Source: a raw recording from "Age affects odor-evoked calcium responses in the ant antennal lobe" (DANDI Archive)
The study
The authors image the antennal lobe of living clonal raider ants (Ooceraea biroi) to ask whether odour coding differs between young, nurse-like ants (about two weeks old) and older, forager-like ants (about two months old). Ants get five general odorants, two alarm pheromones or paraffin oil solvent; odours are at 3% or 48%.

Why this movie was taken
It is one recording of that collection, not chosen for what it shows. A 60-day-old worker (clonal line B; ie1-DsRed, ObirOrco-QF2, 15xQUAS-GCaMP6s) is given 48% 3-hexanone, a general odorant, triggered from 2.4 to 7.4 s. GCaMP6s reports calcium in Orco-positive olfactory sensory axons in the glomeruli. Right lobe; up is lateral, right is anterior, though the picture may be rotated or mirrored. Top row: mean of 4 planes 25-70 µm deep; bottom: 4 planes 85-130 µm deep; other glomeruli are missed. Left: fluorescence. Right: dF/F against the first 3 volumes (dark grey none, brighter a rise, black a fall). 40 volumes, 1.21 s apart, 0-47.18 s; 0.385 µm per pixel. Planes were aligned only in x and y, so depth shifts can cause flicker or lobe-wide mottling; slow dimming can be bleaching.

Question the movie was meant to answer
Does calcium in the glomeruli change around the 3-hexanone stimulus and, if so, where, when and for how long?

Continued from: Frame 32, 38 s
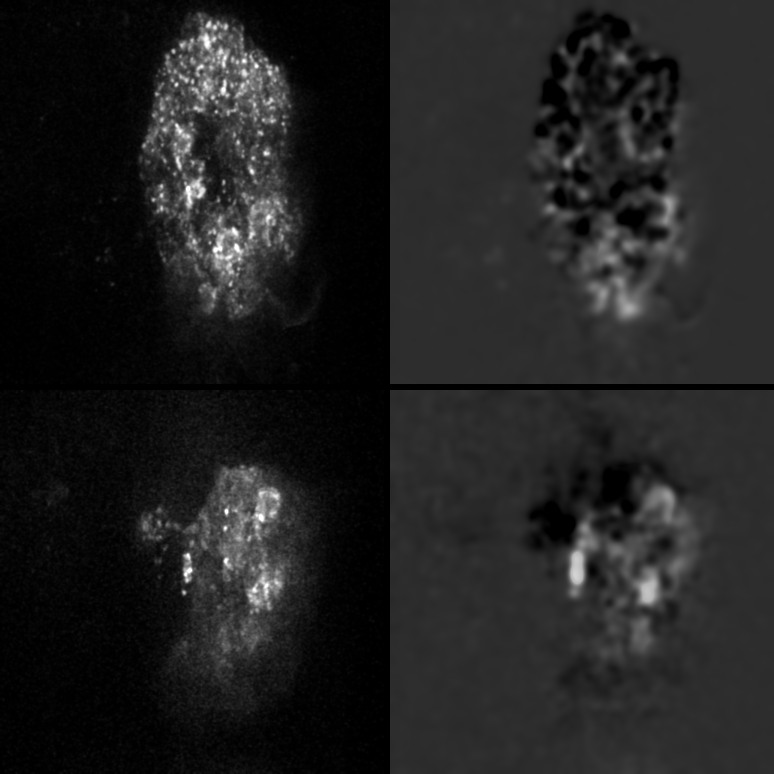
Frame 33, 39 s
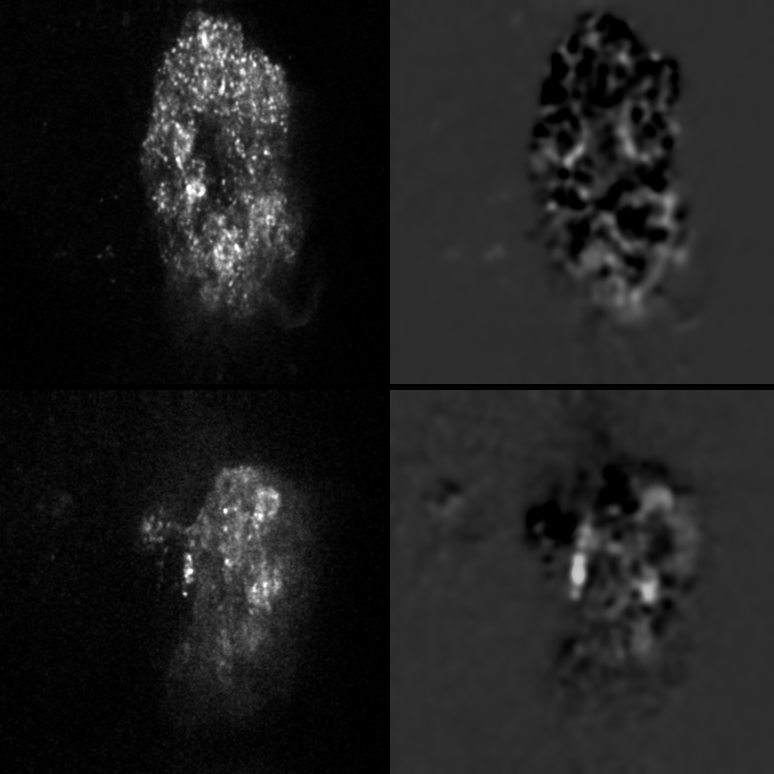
The lobe has slipped again, so the softening of the shallow mosaic that I took at 38 s as a partial return toward the original depth did not last. The falls deepen and spread within one volume. The two shallow medial glomeruli blur and lose most of the rise they had just gained, too fast for GCaMP6s decay alone. Outside the lobe, a faint structure posterior to the deep planes now shows a fall with a rise on its medial side, and the curved fibre beside the shallow medial tip has a weak rise where it had a slight fall. Both suggest sideways tissue shift, probably with some distortion, as well as a change in depth.

Every deep rise drops together. The lateral-anterior terminals fall from about 31 to 21%, now a cap rather than a ring, the anterior rise medial to them keeps a bright core but loses more than half of its overall gain, and the beaded posterior row dims slightly. A simultaneous loss points to displacement, so this volume says little about how fast calcium is clearing.

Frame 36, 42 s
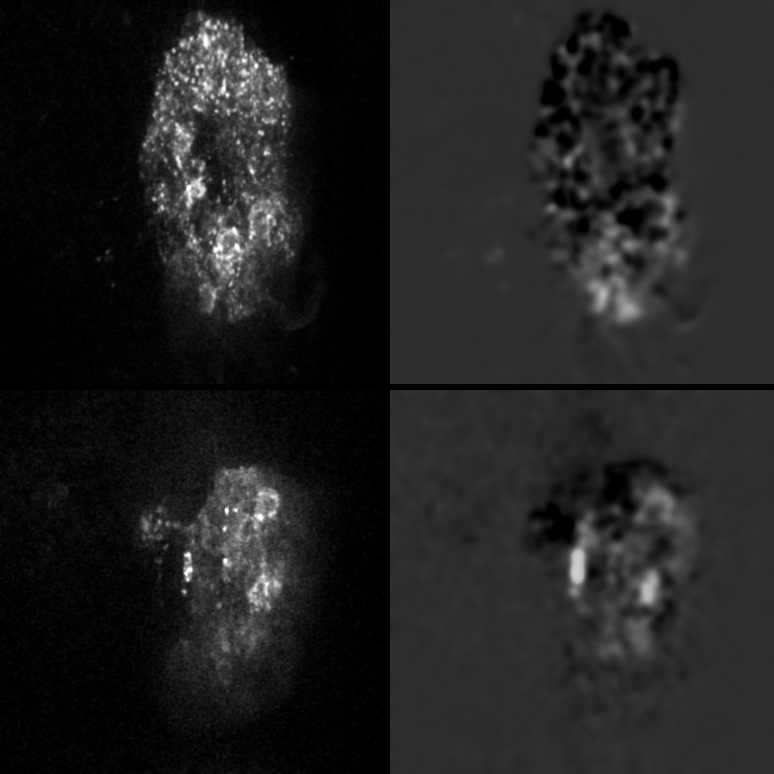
The lobe has probably swung back to nearly the position it held at 38 s, with no sign of new odour-driven calcium almost 35 s after the trigger ended. The shallow mosaic barely changes until 41 s, then its falls soften within one volume as the two shallow medial glomeruli sharpen again into punctate terminal fields with a clear rise. The return of this pairing suggests that the tissue moves between similar positions, perhaps driven by muscle or gut contractions, rather than that these axons fire again.

Because the two views match, their difference is a fairer measure of calcium than the volumes between. The lateral-anterior rise, weak and partly ring-like, has gone from about 31 to 24%, and the anterior rise medial to it from about 34 to 28%, although the latter regained what it lost at 39 s. Both fit a slow, continuing clearance. The beaded posterior row returns to its 38 s level, so it neither fades nor grows. The isolated deep glomerulus stays dim, so the original depth has not been regained.

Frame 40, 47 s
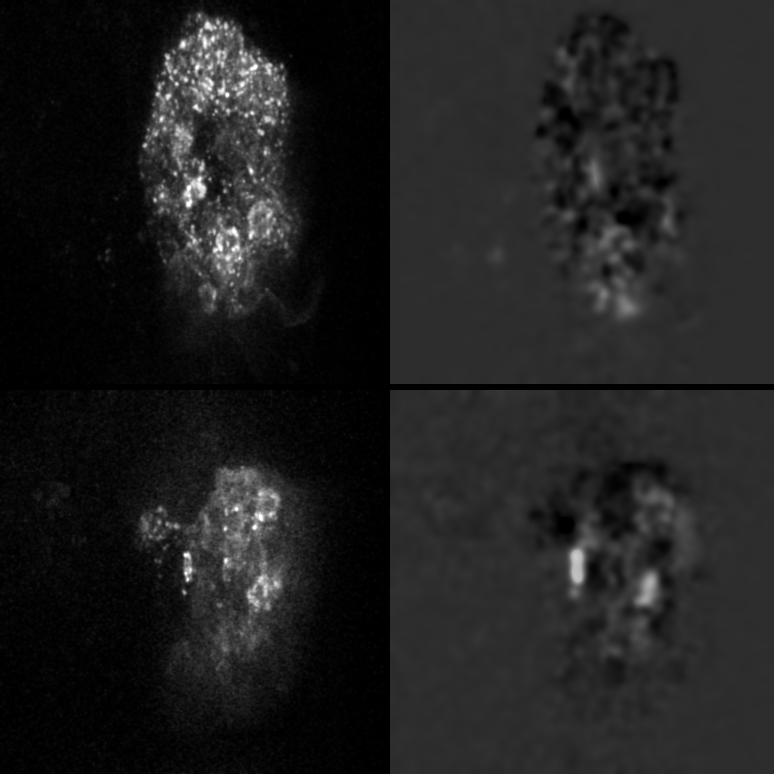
Calcium in both deep anterior inputs has fallen most of the way back almost 40 s after the trigger ended. The lobe swings much of the way back toward its original depth in the last volume, giving a second near-baseline view that closely matches the one at 18 s. Between those two views the lateral-anterior rise falls from about 62 to 13%, now weak and broken, and the anterior rise medial to it from about 69 to 20%, although its core is still clearly bright. Similar tissue is in section both times, so this is the best evidence for slow clearance, probably as 3-hexanone leaves the antenna and receptor firing wanes.

The shallow medial pair blurs at 44 s and stays dull to 46 s, then sharpens at 47 s as the shallow falls soften and the isolated deep glomerulus loses much of its dimming, so the pair again follows movement. The beaded posterior row stays at nearly twice its baseline in this view, higher than at 18 s, which a depth offset cannot easily explain. Its late onset still makes a 3-hexanone response doubtful.

Overall, 3-hexanone probably recruited several deep inputs for tens of seconds; movement leaves their number and amplitude unsettled.

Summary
Olfactory receptor neurons in the antenna send Orco-positive axons to glomeruli in the antennal lobe. When odour makes them fire, calcium enters their terminals and GCaMP6s reports this input. The terminals were at rest at 0 s, and the deep planes stayed flat until about 5 s. A weak rise at the shallow medial tip at 4-5 s is not good evidence of a response, because that tip flickers with movement, also before odour in other trials.

At 6 s the lobe shifted, probably in depth, leaving a mosaic of false rises and falls. Deep inputs rose at the same time: a lateral-anterior glomerulus at 6-7 s, an anterior one medial to it from 7 s, and central and more medial patches by 8 s. They peaked at about 8-12 s, after the trigger ended, with the two anterior ones near 70%. The central patch was falling by 16 s. The anterior pair then declined slowly: between two closely matched, near-baseline views at 18 and 47 s, one fell from about 62 to 13% and the other from 69 to 20%. Lingering 3-hexanone could have sustained firing. A beaded posterior row brightened from about 15 s, roughly doubled by 31 s and stayed bright.

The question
Yes for the deep planes, with limits. Calcium probably rose in several deep sensory inputs from 6-7 s, about 4 s after the trigger began, peaked shortly after it ended and decayed over tens of seconds, not quite reaching baseline by 47 s. A second, steadier 3-hexanone trial of the same ant shows the same onset, the same medial anterior glomerulus and a similar decay, while its lateral-anterior rise is weaker, so displacement may have inflated that one here. Two other old ants given the same dose also respond deeply from 6-7 s. The shallow response is unresolved. The isolated deep glomerulus dims with movement, which is not evidence of inhibition, and it does not dim in the steadier trial. Exact amplitude and number of inputs remain uncertain, and no solvent trial was compared.

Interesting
1. The beaded posterior row brightens late and stays bright while the lobe moves in and out of its original position. In the same ant it falls by half during another 3-hexanone trial and rises by more than half during 4-methyl-3-heptanol, beginning before other inputs. It could be a small terminal field with slow calcium changes of its own, perhaps spontaneous firing or damage, or sensitivity to the pheromone. Confidence in a calcium change is moderate, in its cause low. Longer odour-free recordings and solvent trials would test it.

2. The two anterior inputs differ in tuning. In the pheromone trial of this ant the medial one rises by about a third and the lateral one does not, although both rise to 3-hexanone. Their receptors may differ in breadth. Confidence is moderate, from one trial of each. Repeated, randomised odours with depth correction would test it.

3. The lobe moves repeatedly between similar positions, first as the odour response begins. Muscle or gut contractions could drive this, perhaps as a reaction to odour, but the repeat trial shows no such jump then. I am fairly sure of the movement, but not of its cause. Filming the body during odour and solvent trials would help.

